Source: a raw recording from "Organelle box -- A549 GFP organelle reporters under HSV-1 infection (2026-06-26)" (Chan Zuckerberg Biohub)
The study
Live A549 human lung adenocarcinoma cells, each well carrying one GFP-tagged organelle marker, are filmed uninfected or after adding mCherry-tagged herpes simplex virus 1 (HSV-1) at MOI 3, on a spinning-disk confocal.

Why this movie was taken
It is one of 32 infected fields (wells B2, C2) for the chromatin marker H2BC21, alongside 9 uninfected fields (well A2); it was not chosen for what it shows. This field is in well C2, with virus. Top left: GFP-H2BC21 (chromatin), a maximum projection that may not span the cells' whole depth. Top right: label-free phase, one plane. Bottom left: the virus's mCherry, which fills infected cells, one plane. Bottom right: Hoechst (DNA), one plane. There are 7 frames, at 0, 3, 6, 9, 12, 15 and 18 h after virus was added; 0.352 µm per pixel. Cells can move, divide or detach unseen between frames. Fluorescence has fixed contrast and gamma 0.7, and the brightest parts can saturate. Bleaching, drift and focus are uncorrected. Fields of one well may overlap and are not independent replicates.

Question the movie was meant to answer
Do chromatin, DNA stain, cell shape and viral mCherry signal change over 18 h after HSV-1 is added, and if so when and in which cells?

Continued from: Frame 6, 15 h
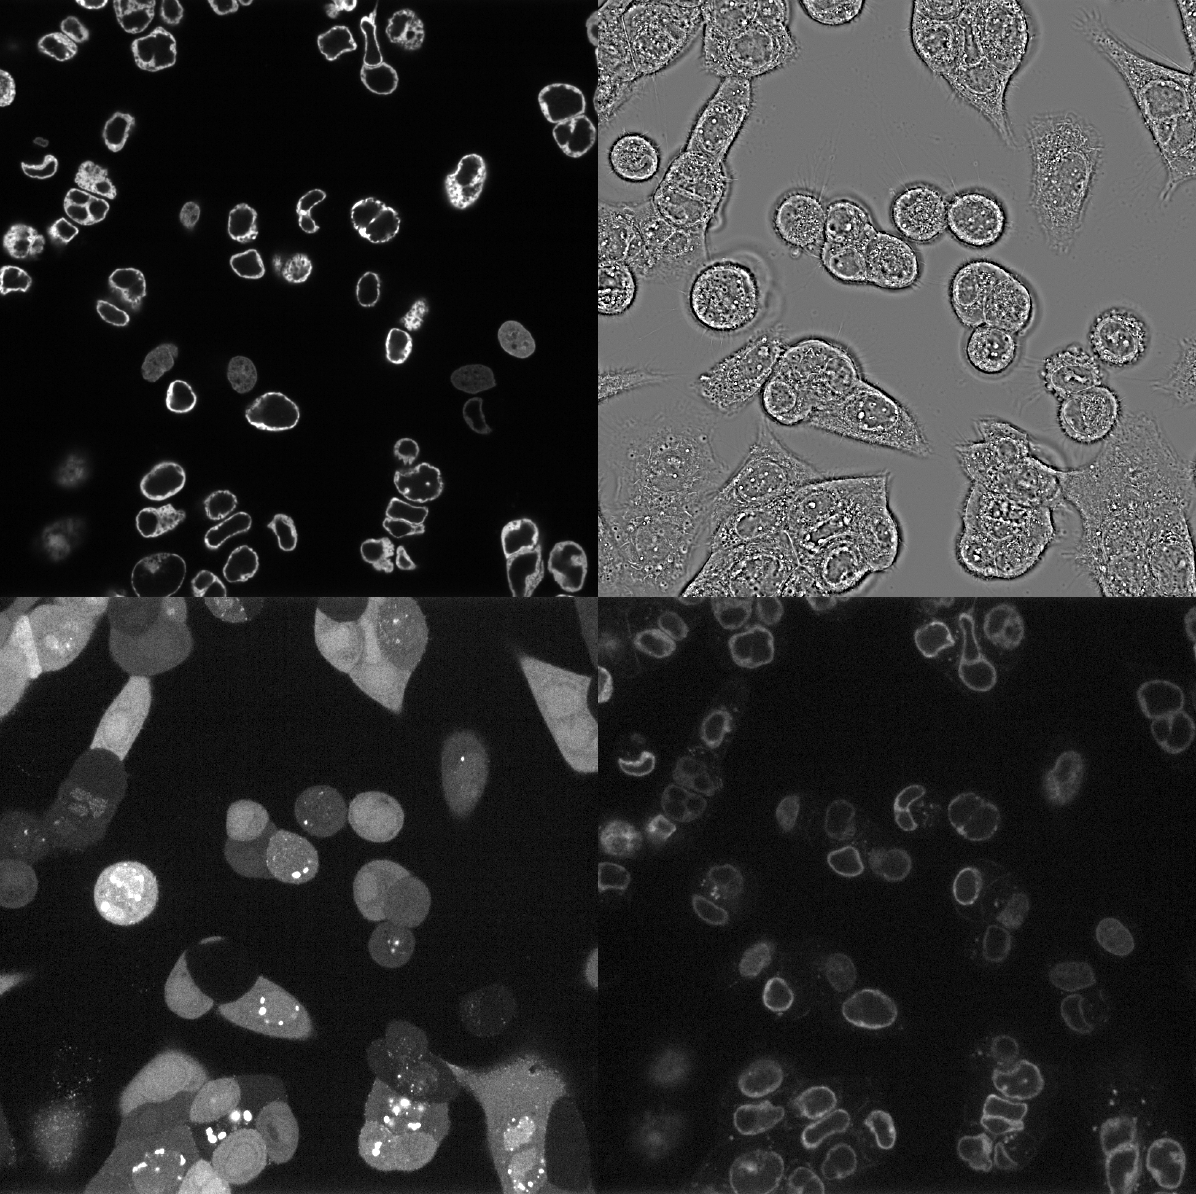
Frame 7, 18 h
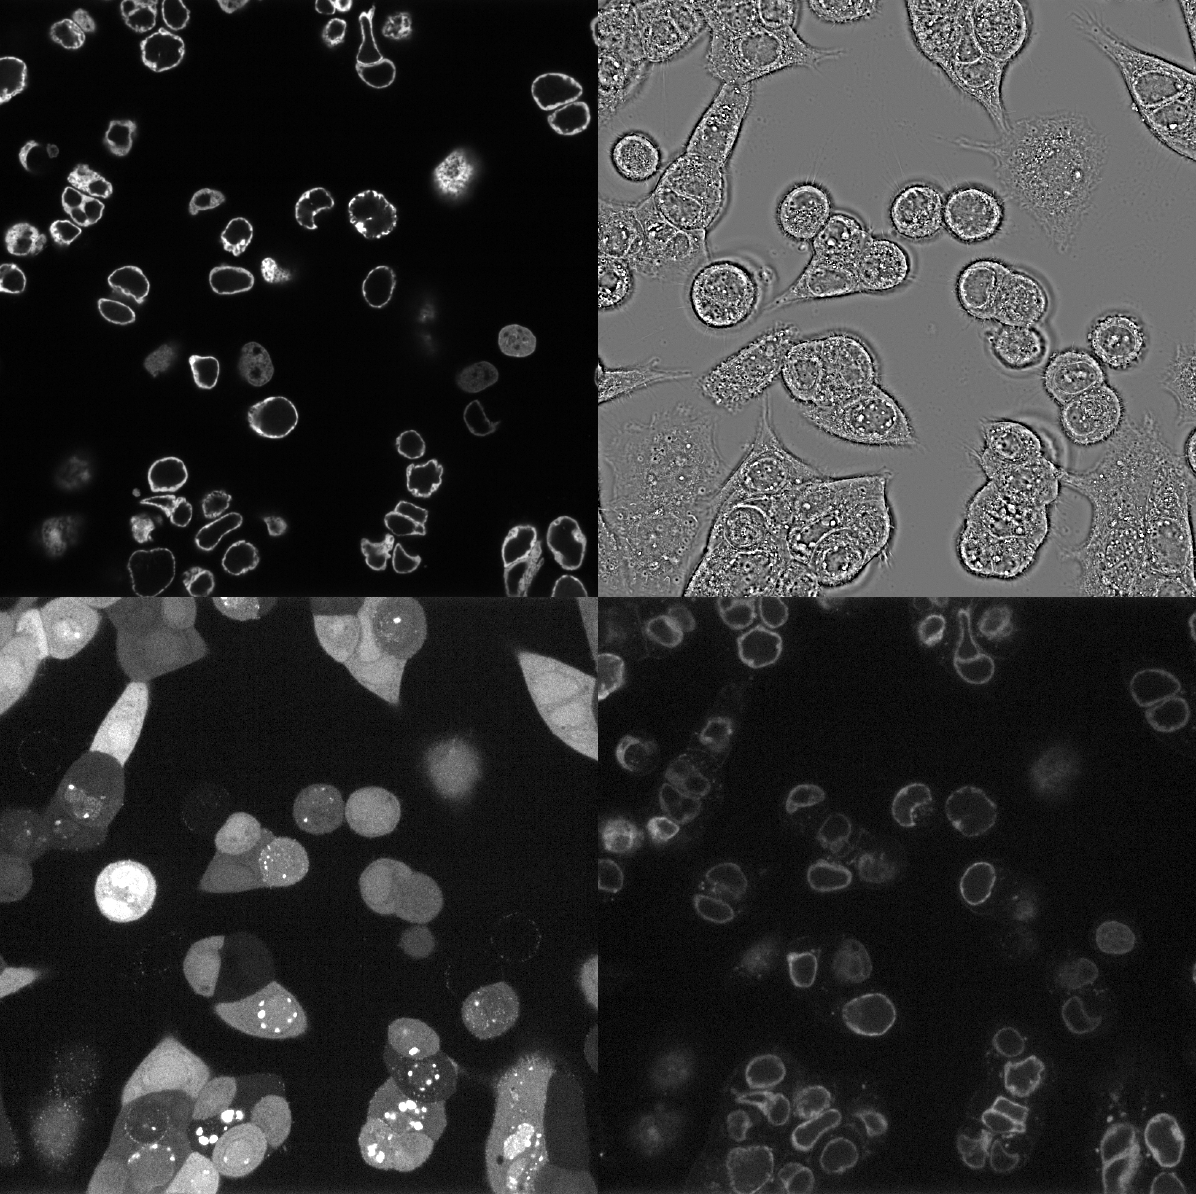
By 18 h viral protein is still accumulating, even in late cells. The cell with crescent-shaped chromatin in the right-hand group, only faintly positive at 15 h, now has clear mCherry. In the left-hand cluster, the lobed mCherry pattern in the recently subdivided nucleus has gained bright puncta. In the lower elongated cell, more puncta now ring the nuclear interior, consistent with viral protein assembling or aggregating inside replication compartments.

The wedged cell is probably starting too: its mCherry is weak but now clearly above background, and its chromatin shows larger round voids, though nucleoli could contribute to those. Several cells with little or no diffuse mCherry have a dotted mCherry outline, perhaps virus or debris released by neighbours and held at their surface. Two of them keep ordinary chromatin. Another, a small round cell at the left, has had a hollow nucleus since 12 h yet still no diffuse mCherry, so the reporter can miss a cell whose chromatin is altered.

The strand dividing the formerly elongated cell's nucleus is largely absent again, so compartment merging remains possible, but nuclear rotation could hide it. One mCherry-positive central cell has respread. By contrast, a small positive cell has shrunk from about 16 to 12 µm across, lost its puncta and sharp nuclear signal and become irregular, so it may be dying, although its nucleus may have left focus. Most infected cells remain attached.

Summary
HSV-1 uses the host nucleus to express and copy its genome, and growing replication compartments can push chromatin aside. At 0 h this A549 sheet was spread and mCherry-negative, with chromatin out of focus. At 3 h most nuclei were evenly textured, but one already had H2B and DNA confined to a rim and strand, and two cells had rounded around interphase nuclei. By 6 h about a quarter of nuclei lay in mCherry-positive cells, and several nuclei contained large chromatin-poor spaces. Displacement reached about half of the nuclei by 9 h as cells retracted into clusters. By 12 h about three-quarters were hollowed and most were mCherry-positive, and puncta multiplied over some nuclei. Late cells followed at 15 and 18 h, while a few kept ordinary chromatin. No clear mitosis is seen after 3 h. Most positive cells were still attached at 18 h, and some had spread again, but one had shrunk and may be dying. The spaces are probably replication compartments, and the puncta viral assemblies or aggregates, but neither was marked directly.

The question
Largely yes: all four readouts change. H2B and Hoechst move together from an even texture to rims: one clear case at 3 h, roughly one nucleus in six at 6 h, about half at 9 h, three-quarters at 12 h and about 80% at 15–18 h. Diffuse mCherry is clear in a subset at 6 h, detectable in over half by 9 h and in about 90% by 18 h. A few cells round by 3 h; cover of the field then falls from about 93% at 3 h to 78% at 6 h and 65% at 9 h, including around cells without evident mCherry, so shape is the least specific sign in a single cell. In two uninfected fields cells keep dividing, cover rises (58 to 79% and 64 to 85%), mCherry stays at background and nuclei do not hollow progressively, while another infected field of this well repeats the changes. The field-wide retraction therefore goes with infection. Three-hour sampling, the poor 0 h focus and uncertain tracking limit exact onset times.

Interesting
1. Chromatin displacement and mCherry do not keep one order. Some nuclei hollow before any reporter is detectable (9 h; one small round cell from 12 to 18 h), others are evenly filled in positive cells (6 h), and most show both within one interval. The reporter may mature slowly or start below detection, or cells may differ in viral DNA replication. I am fairly confident that the order varies. Test with minute-scale imaging, ICP4 and ICP8 staining, and a viral DNA polymerase inhibitor.

2. Infected cells differ in reporter pattern: some are bright and diffuse, while others are dominated by puncta, several lying in chromatin-poor spaces (6 to 18 h). The puncta could be capsid assembly sites, replication compartments or aggregates. The pattern is clear, its meaning uncertain. Test by staining capsid protein and ICP8, then correlative electron microscopy.

3. At 18 h some cells with little or no diffuse mCherry have dotted mCherry outlines, and two of them keep ordinary chromatin. Released virus or debris may be bound at the surface, and those two may be late-infected or resistant. I am moderately sure of a surface location, not of its cause. Test with z-stacks, surface glycoprotein staining without permeabilization, and longer imaging with entry blocked.

